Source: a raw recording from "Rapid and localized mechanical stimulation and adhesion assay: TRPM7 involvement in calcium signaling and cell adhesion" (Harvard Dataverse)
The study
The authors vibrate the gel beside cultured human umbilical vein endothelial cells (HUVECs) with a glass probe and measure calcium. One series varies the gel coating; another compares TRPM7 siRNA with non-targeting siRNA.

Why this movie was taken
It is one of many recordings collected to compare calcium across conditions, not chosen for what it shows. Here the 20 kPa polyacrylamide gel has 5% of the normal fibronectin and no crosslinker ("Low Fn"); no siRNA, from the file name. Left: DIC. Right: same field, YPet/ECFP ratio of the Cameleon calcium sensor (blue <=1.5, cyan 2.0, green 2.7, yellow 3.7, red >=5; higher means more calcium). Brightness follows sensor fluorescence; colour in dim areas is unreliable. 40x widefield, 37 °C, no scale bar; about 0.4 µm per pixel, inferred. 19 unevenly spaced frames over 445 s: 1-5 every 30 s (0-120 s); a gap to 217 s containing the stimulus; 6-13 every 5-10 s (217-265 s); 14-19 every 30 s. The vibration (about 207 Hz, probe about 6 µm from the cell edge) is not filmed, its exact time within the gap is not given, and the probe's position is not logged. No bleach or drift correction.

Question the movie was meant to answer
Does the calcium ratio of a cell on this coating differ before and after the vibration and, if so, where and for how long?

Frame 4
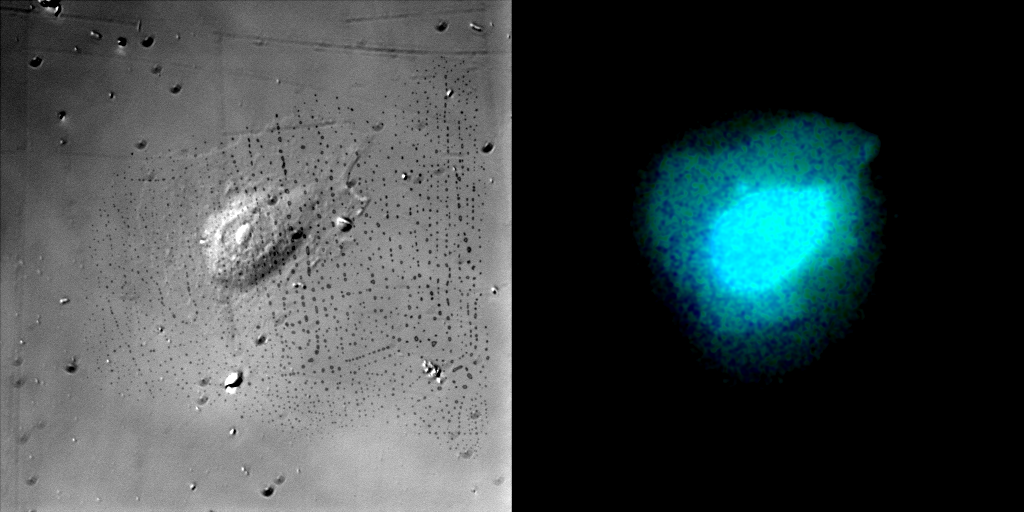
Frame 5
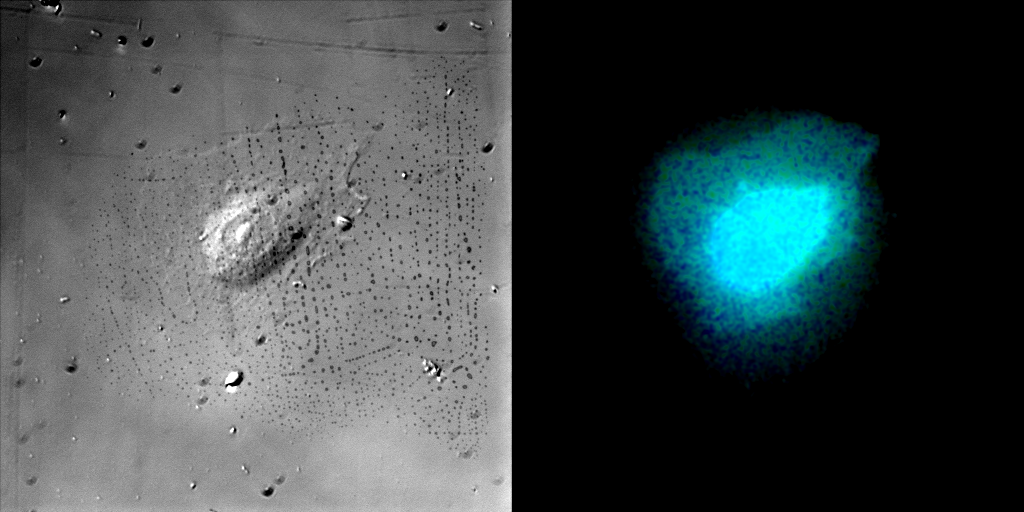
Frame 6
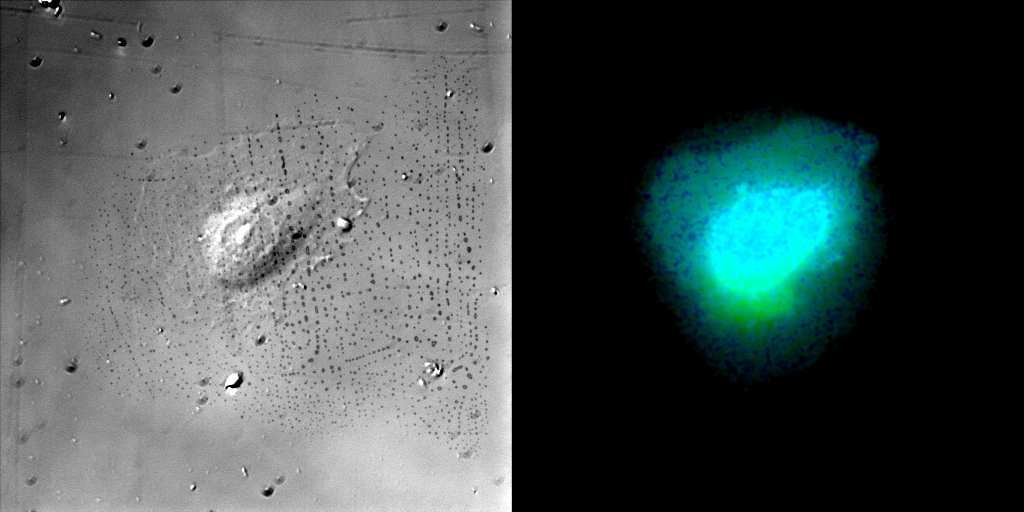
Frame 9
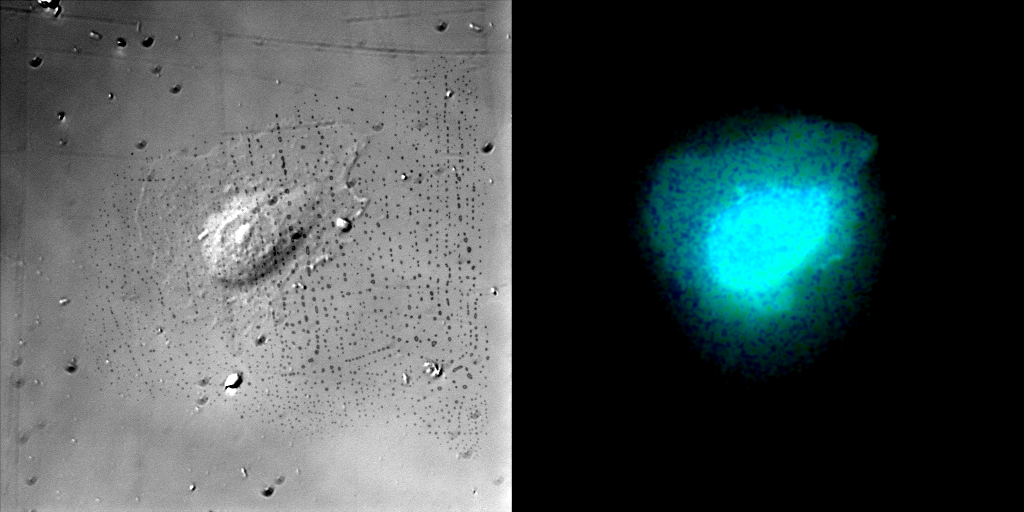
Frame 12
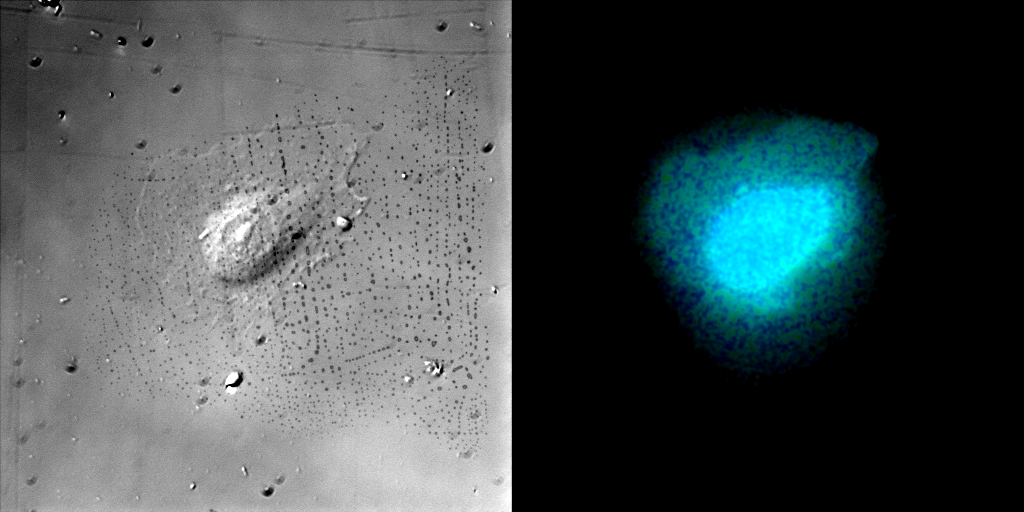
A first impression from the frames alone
One small calcium transient stays local and is still growing in the first sample after the vibration. Seen: Cameleon is flat in frames 1-5, raised at one flank in frame 6 (217 s), larger in frame 7 (222 s), mostly faded in frame 8 and only a remnant in frame 9. The rest of the body and the far skirt change little, and no second rise follows. Known: in this kind of assay, local and cell-wide responses both occur in HUVECs. Inference: influx or a short store release stayed below the threshold for a regenerative wave. Sparse adhesion may have weakened force transfer, but one cell cannot show this, and a spontaneous event is possible.

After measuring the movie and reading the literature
A small, brief calcium rise near one edge
After the gel beside it was shaken, this weakly attached blood-vessel cell showed a small calcium rise on one flank that grew for at least five seconds, stayed mostly local and was gone within half a minute, much as the authors describe for this assay.

What could not be tested comes first: there is no sham movie, no logged probe position and no separate fluorescence channel, so the cause and the calcium source are inferred from timing and from published work.

The cell sits on a gel with one-twentieth of the usual fibronectin. In 5 of 5 baseline frames its calcium ratio is flat. In the first frame after the unfilmed vibration, at 217 s, one flank and the thin cytoplasm beside it are raised over 10% of the cell. Five seconds later the raised area is 20%, and by 237 s none remains above the same level. In a circle of the authors' size the rise is 14% and then 26%, against a scatter of 0.5%. With fixed weights the unsaturated excess also grows, 175 to 254, so the patch did not merely spread. The signal falls to about 2% beyond 120 pixels. The first reader's description is correct for this one event.

Was the vibration the cause? In the 6 movies, 4 cells responded and 4 of 4 were already raised in the first frame after the gap. That favours the vibration, but sparse baseline sampling could miss short spontaneous events. I first took new wrinkles at the flank as a mark of the probe. That failed its control: over equal intervals after the stimulus the same area changes as much. Motion can also produce false local colour, as one frame of another cell shows, though as thin paired fringes unlike this broad patch.

This is the weakest of the 4 responders. Two of the 3 other Low Fn cells gave local transients of 129% and 140%, 1 of 3 gave none, the uncoated cell gave no clear response and the fully coated one went cell-wide. The rise was still growing after the first sample in 3 of 4 responders, so that feature is not special.

The mechanistic reading is only partly supported. The group's 2011 paper shows that calcium entry starts such responses and that blocking store release leaves mainly local ones. A local rise without a store-driven wave is therefore plausible here, but 2 of 2 much larger local responses also failed to become global, so small size does not explain it. Four Low Fn cells ranging from none to 140% cannot show an adhesion effect in one of them.

The source paper, opened in full text, describes this event type as typical: a transient near the probe, weaker farther away, reduced on Low Fn gels. Only this cell's particular time course is left as new. A later local loss of sensor brightness occurs in 1 of 4 responders and is within ordinary edge movement. The finding is real and ordinary.

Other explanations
1. Spontaneous local event coinciding with the 97 s gap. For: no sham; one cell; no independent probe mark. Against: no such event in 5 of 5 baseline frames or after f9 here; in four movies tested, 1 of 20 baseline frames had a sizeable local patch and that one is a motion fringe; 4 of 4 responders rise right after the gap. But baseline frames are 30 s apart, so events as short as this one could be missed. About 11%.

2. Ratio artefact from motion, thickness or channel alignment. For: 04-23 C8 frame 5 shows it can happen (0.245 log, 933 px), and sensor brightness at this flank drops later. Against: broad unpaired patch, smooth decay, frame shift at most 0.15 px; ratio returns to baseline while brightness keeps falling. About 6%.

3. Stayed below the threshold for a store-driven wave (the reader's reading). Published support in kind: thapsigargin or U73122 leaves mainly local responses. Not tested here. 2 of 2 other local Low Fn responses were about five times larger (129%, 140%) and still local, so small size alone does not explain locality. About 25% as the cause of locality.

4. Sparse adhesion weakened force transfer. Published as a group trend. In the 4 Low Fn cells opened responses were 0, 26, 129 and 140%, so one cell cannot show it; probe distance or cell variation would do as well.

5. Passive spread of one brief pulse explains the enlargement. Excess still rose from 175 to 254 between f6 and f7, so further entry, release or sensor lag is needed; which one is untested.

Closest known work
PMC4422584 (source; opened), nearest: same cells, sensor, gel and vibration; local transient near the probe reported as typical and reduced on Low Fn. Left as new: only this cell's time course and footprint, a description rather than a finding.

PMC3203865 (Nishitani 2011; opened): HUVECs on fully coated gel, horizontal vibration about 140 Hz; local responses in 20% and global in 80% of controls; local ones dominate after thapsigargin, U73122, gadolinium or ML-7; EGTA abolishes most. Differs: stronger coating and other probe motion.

PMC6685976 (search result only, not opened): local Piezo1 calcium flickers from cell-generated traction; bears on the spontaneous rival.

PMC4337650 (search result only, not opened): force-induced plasma-membrane and ER calcium signals in human MSCs; different cell and stimulus.

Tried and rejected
- DIC wrinkles as a probe mark: visible between f5 and f6 but dropped as evidence. Gap-matched post-stimulus pairs change as much (median 0.75 against 0.75). In the other responders, stimulus gap against pre-stimulus pair: 0.45 against 0.39 in 04-20 C3, 0.45 against 1.00 in 04-23 C8, 1.07 against 0.62 in the fully coated cell, whose post pairs change more still, 1.56-1.95.
- My first draft said the DIC change 'about doubled' in 04-20 C3. That compared unequal intervals and is withdrawn.
- Lasting sensor loss as a general after-effect: 0 of 3 other responders.
- Whole-cell response: rejected; about 0.02 log beyond 120 px against 0.22 at the peak.
- Focus jump or drift: rejected.
- Front speed: abandoned. The f6 peak moves between x=739 and x=759 with smoothing, with only two samples.
- Uncoated cell's 'peak': outside a reliable area, baseline SD 11%, not counted.
- Pre-stimulus patch in 04-23 C8 frame 5: paired fringes at a moving body and debris; read as motion artefact.

